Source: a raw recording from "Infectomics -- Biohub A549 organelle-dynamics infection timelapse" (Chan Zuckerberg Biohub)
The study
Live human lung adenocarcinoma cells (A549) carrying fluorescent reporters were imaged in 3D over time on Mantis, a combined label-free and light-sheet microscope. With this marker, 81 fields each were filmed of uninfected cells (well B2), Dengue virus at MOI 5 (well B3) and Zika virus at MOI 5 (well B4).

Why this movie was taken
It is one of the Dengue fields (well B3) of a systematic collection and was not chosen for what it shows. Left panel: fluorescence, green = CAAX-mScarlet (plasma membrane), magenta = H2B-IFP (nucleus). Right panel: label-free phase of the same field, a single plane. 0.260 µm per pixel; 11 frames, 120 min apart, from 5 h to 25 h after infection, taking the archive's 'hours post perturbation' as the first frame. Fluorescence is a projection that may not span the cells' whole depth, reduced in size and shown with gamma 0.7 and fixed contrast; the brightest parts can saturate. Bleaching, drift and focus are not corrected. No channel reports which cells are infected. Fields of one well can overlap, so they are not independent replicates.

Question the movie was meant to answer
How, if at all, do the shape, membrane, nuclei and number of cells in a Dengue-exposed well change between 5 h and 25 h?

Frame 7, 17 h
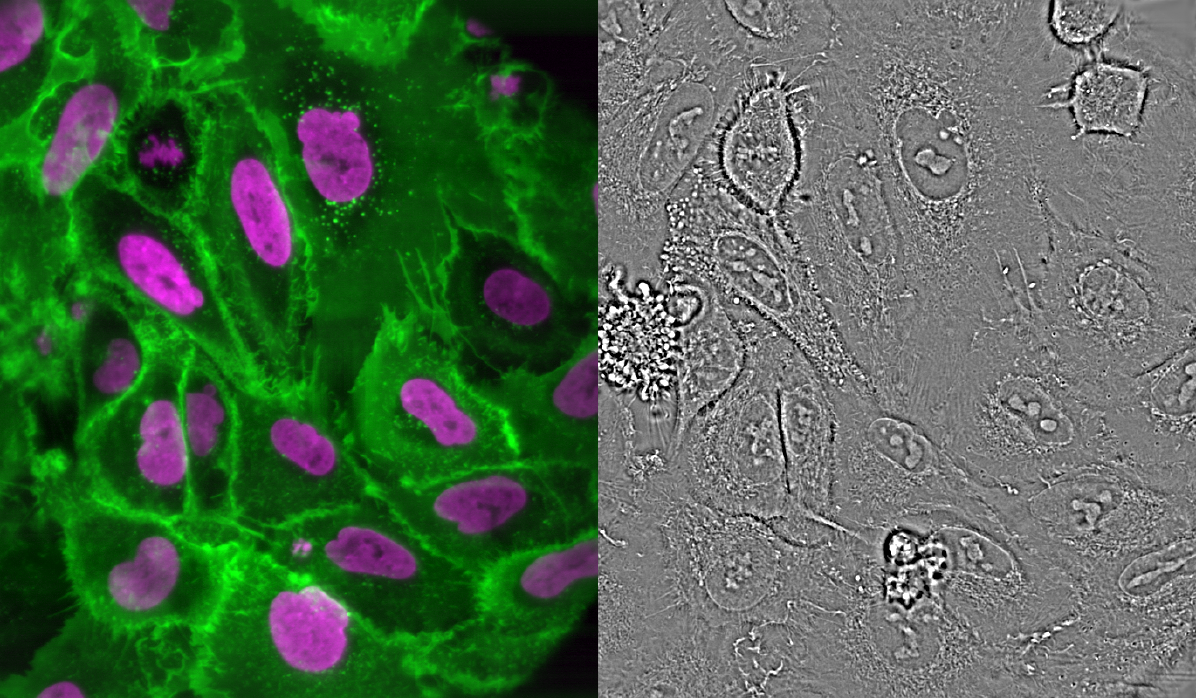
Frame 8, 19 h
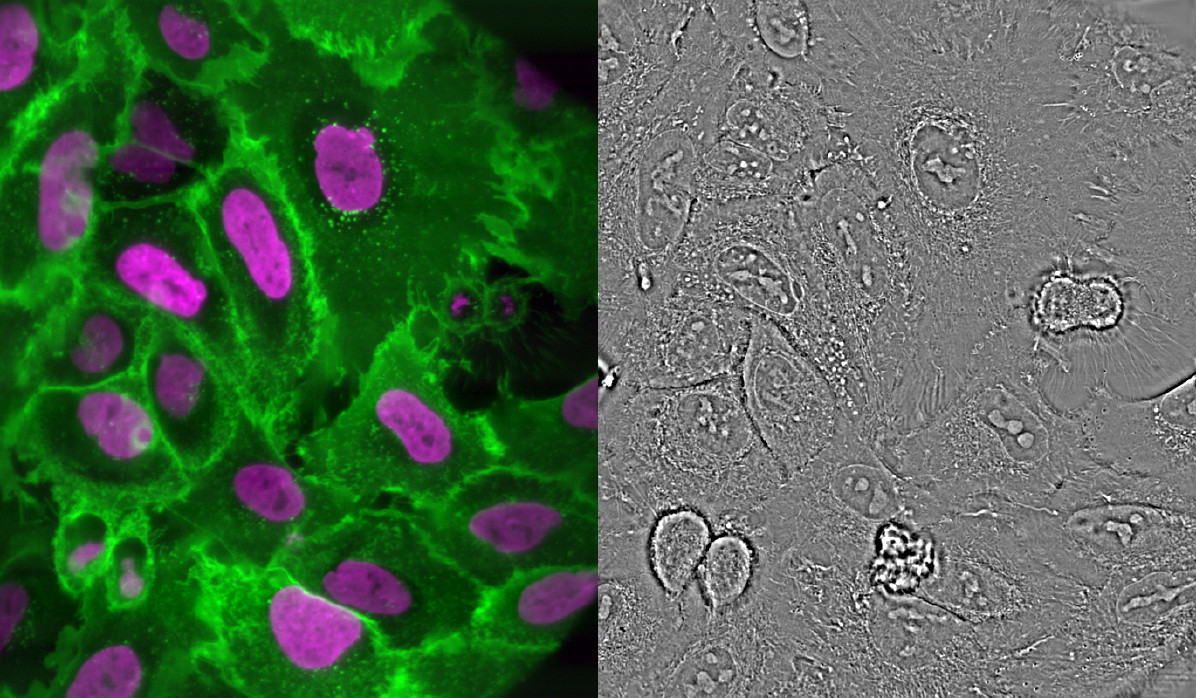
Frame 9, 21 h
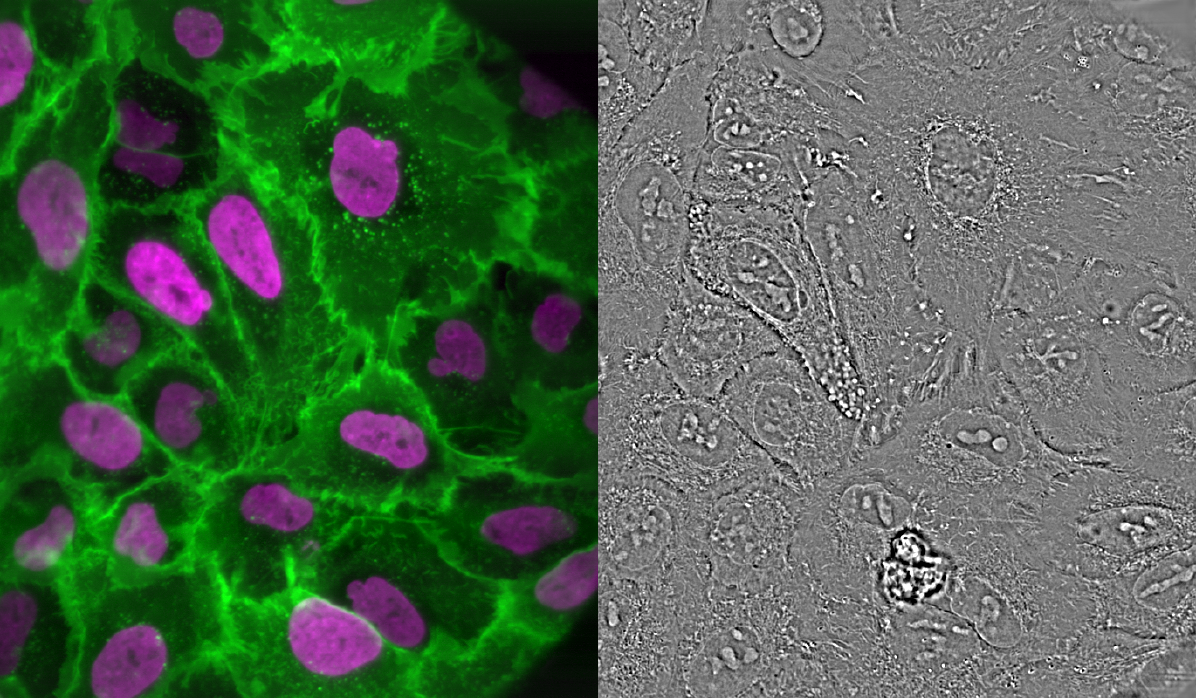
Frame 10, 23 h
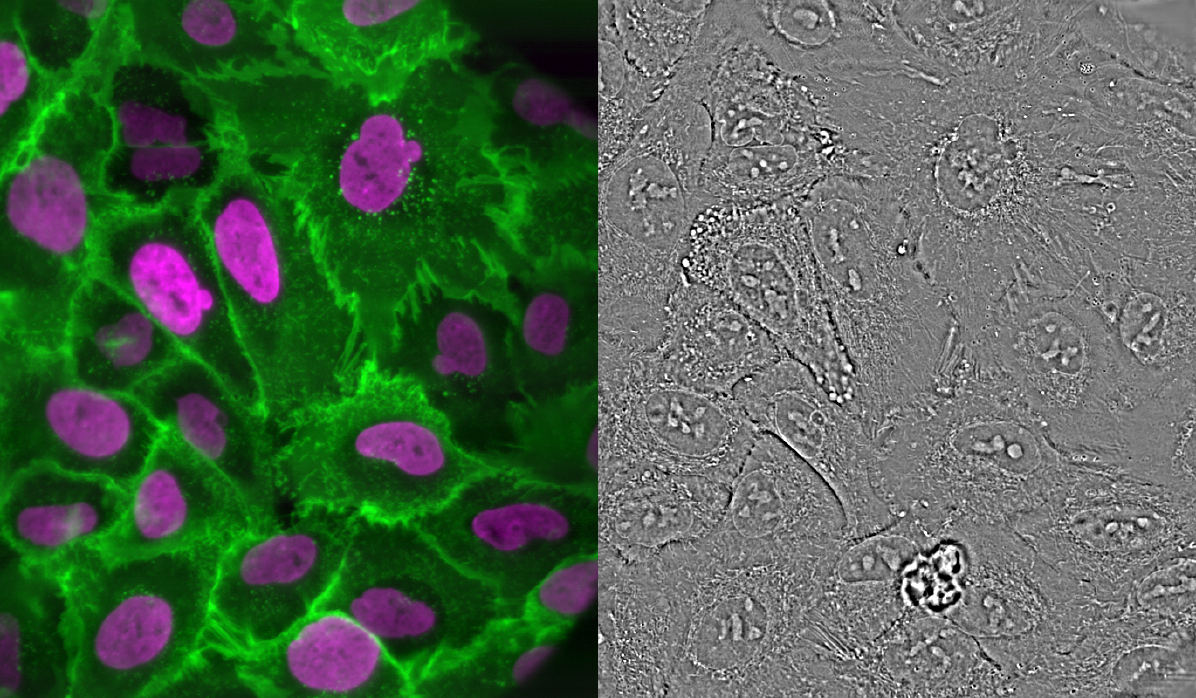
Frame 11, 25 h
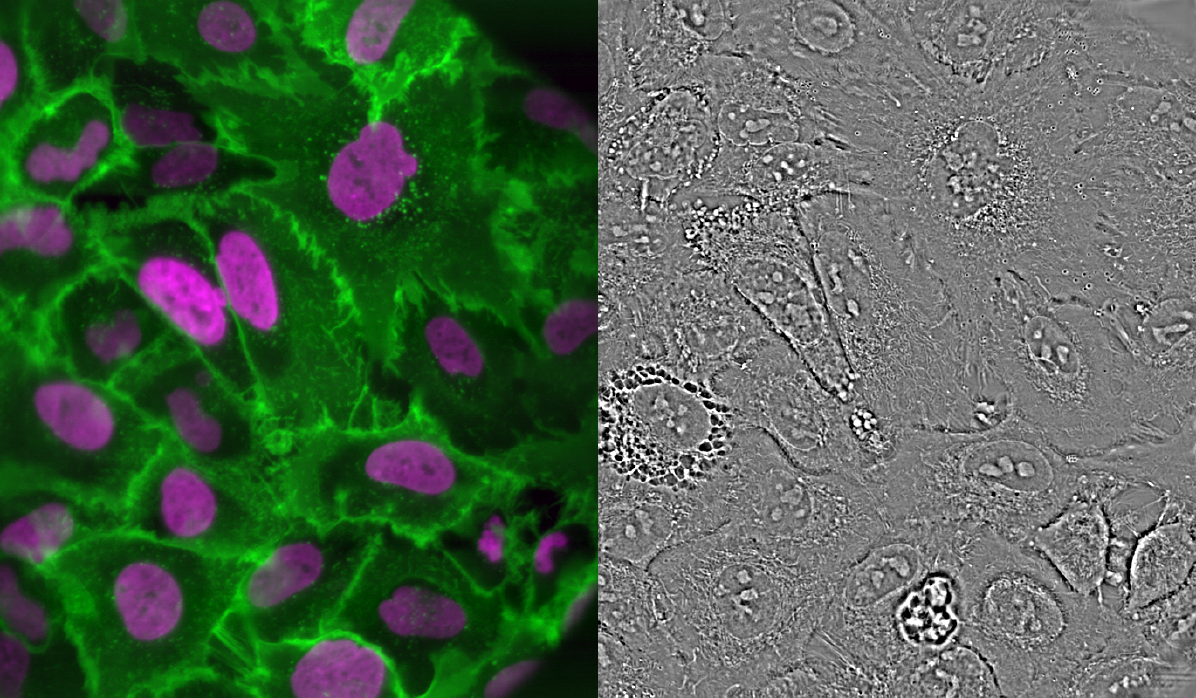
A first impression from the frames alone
Abrupt vacuolation around an intact nucleus. Seen: a cell that looks ordinary in phase at 23 h is packed at 25 h with phase-dark rounded bodies around a nucleus that keeps its nucleoli and smooth H2B-IFP outline. Neighbours are not affected. Known: Zika can vacuolate some cells by swelling the ER, and ionic or endolysosomal stress also makes vacuoles. Inference: this is rapid, single-cell swelling of an internal compartment, with weak CAAX-mScarlet outlining slightly favouring ER. It is the most distinct late phenotype here, but it appears only in the last frame and infection status is unknown.

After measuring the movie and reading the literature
Two dengue-well cells suddenly fill with vacuoles
In a dengue-exposed well, two cells (one in each of 2 of 3 fields checked) filled with bubble-like vacuoles around an unbroken nucleus between 23 and 25 hours, and none was found in two uninfected fields or one Zika field, too few to say that the virus caused it.

No marker reports infection or identifies the compartment, and there is no z-stack or later frame. Cause and mechanism are therefore untested; what follows is a morphology in 2 cells.

The observation is real. A cell at the left edge, followed since 13 h, has ordinary granular cytoplasm at 23 h and a foam of phase-dark bodies at 25 h. Dark pixels around the nucleus rise from 5% to 24%; bodies are mostly 1.1 to 2.7 µm across. The nucleus stays oval with nucleoli, its area within the earlier range, though H2B signal falls about 9%.

A second cell in another Dengue field, B_3_007008, does the same between 23 and 25 h; its dark fraction goes from 8% to 28%. Its nucleus does not fragment but shrinks from 151 to 126 µm² and becomes more indented, so early injury is possible. Two other areas there show partial vacuoles, with pale rounded bodies already present at 23 h in one, so onset is not always within one interval.

The count is 2 of 3 Dengue movies against 0 of 2 uninfected and 0 of 1 Zika. By movie this is not significant (one-sided p = 0.20; 0.40 without the movie that raised the question), and there is one well per condition. Automatic scores did not separate foam from debris, so classing was by eye and unblinded.

Could processing have made it? Phase is a single reconstructed plane, which exaggerates edges and clips about 5% of the cell's box to black, so body sizes and darkness are approximate. It cannot easily explain foam confined to one cell while neighbours keep their texture. The fluorescence projection can hide vacuole rims and cannot place the compartment. The two-hour interval hides intermediates.

The reader's ER clue is not supported: phase and CAAX correlate at 0.096, a value that 41% of random windows reach. The correlation did rise from -0.032 at 23 h, so weak outlining is not excluded. Endolysosomal swelling is an equal rival, and dead material lay near both cells. Non-viral stress also remains.

The nearest work opened is a review describing ER-derived vacuoles and paraptosis-like death in Zika infection, then Dengue-exposed blood monocytes vacuolated at 24 h. The record has no paper. What is left as new is small: two A549 cells in a Dengue-exposed well vacuolating quickly. A blinded count over all 81 fields per well, z-stacks, later frames, and NS3 or dsRNA with ER and LAMP1 staining would decide.

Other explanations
1. Endolysosomal or macropinocytic swelling, including after contact with or uptake of debris. FOR: discrete rounded bodies; in B_3_007008 vacuolating cells lie around a large cell that broke down by 17 h; a granular dead mass lay near the main cell at 17 h. AGAINST: no visible CAAX rims, weak because the fluorescence is a projection. About 40%.
2. Non-viral stress or culture/imaging effect. FOR: both full cases fall in the last frame of one well; dying granular cells occur in every well. AGAINST: 0 of 3 comparison movies show it under the same timing. About 40%, overlapping with 1.
3. Early oncosis. FOR: abrupt; in the second cell nuclear area falls 151 to 126 µm², solidity 0.938 to 0.871; H2B falls about 9% and 13% in the two cells. AGAINST: nuclei unfragmented, nucleoli seen, cell outlines kept. Not excluded; no later frame.
4. Lipid droplets. AGAINST: droplet-like granules nearby are bright in the same plane. The through-focus test was not possible. About 6%.
5. Overlying debris, focus or reconstruction artefact. AGAINST: bodies wrap the nucleus inside the cell outline, neighbours are unchanged, and it repeats in a second field. About 4%.

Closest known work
Nearest opened: PMC6971992 (review, passages read), which describes time-lapse and electron microscopy of extensive ER-derived vacuoles and paraptosis-like death in Zika-infected cells, citing Monel et al. 2017. Same: massive cytoplasmic vacuoles seen by time-lapse. Differs: Zika, with infection and ER origin established. The guessed id for Monel et al., PMC5470047, was not in the collection, so the original was not read.
PMC8121593 (passages read): Dengue-exposed whole blood, MOI 1, 24 h, vacuolated mononuclear cells 82.5% against 24.1% mock. Same: Dengue, about 24 h. Differs: blood monocytes, fixed smears, TNF-alpha link.
PMC6249643 (passages read): label-free tomography of viral cytopathic effects. Same approach; differs: vaccinia, herpes, rhinovirus; no match for 'vacuol' in its text apparent in the passages returned.
Abstracts only: PMC9555206, PMC7697661 (Zika vacuoles in neural progenitors); PMC10803372 (endolysosomal vacuolation); PMC3118192 (methuosis).
LEFT AS NEW: at most a label-free record of 2 cells in a Dengue-exposed A549 well vacuolating within one 2 h interval. The search was limited to open abstracts.

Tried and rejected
First honeycomb detector returned NaN; rerun with clipping. None of the automatic scores separates vacuolated cells from debris. In a check the densest cluster was 12 in the main frame 11 and also 12 in B_3_005005, which has no foamy cell. In a check the main and second cells scored 0.142 and 0.133, while debris in the main movie scored 0.169 and a granular mass in the Zika movie 0.145. Classing of the top 24 patches per group was therefore by eye and unblinded: 2 of 24 Dengue patches and 0 of 24 comparison patches were foamy cells with an unfragmented nucleus; many patches are the same debris in successive frames.
The CAAX clue for ER was tested and not supported. The granular mass in B_3_007008 from 17 h was not counted because it follows breakdown of a large cell. Partial vacuoles in two other areas of that field were not counted as full cases.
All tool calls were used, so nothing further could be run for this revision.

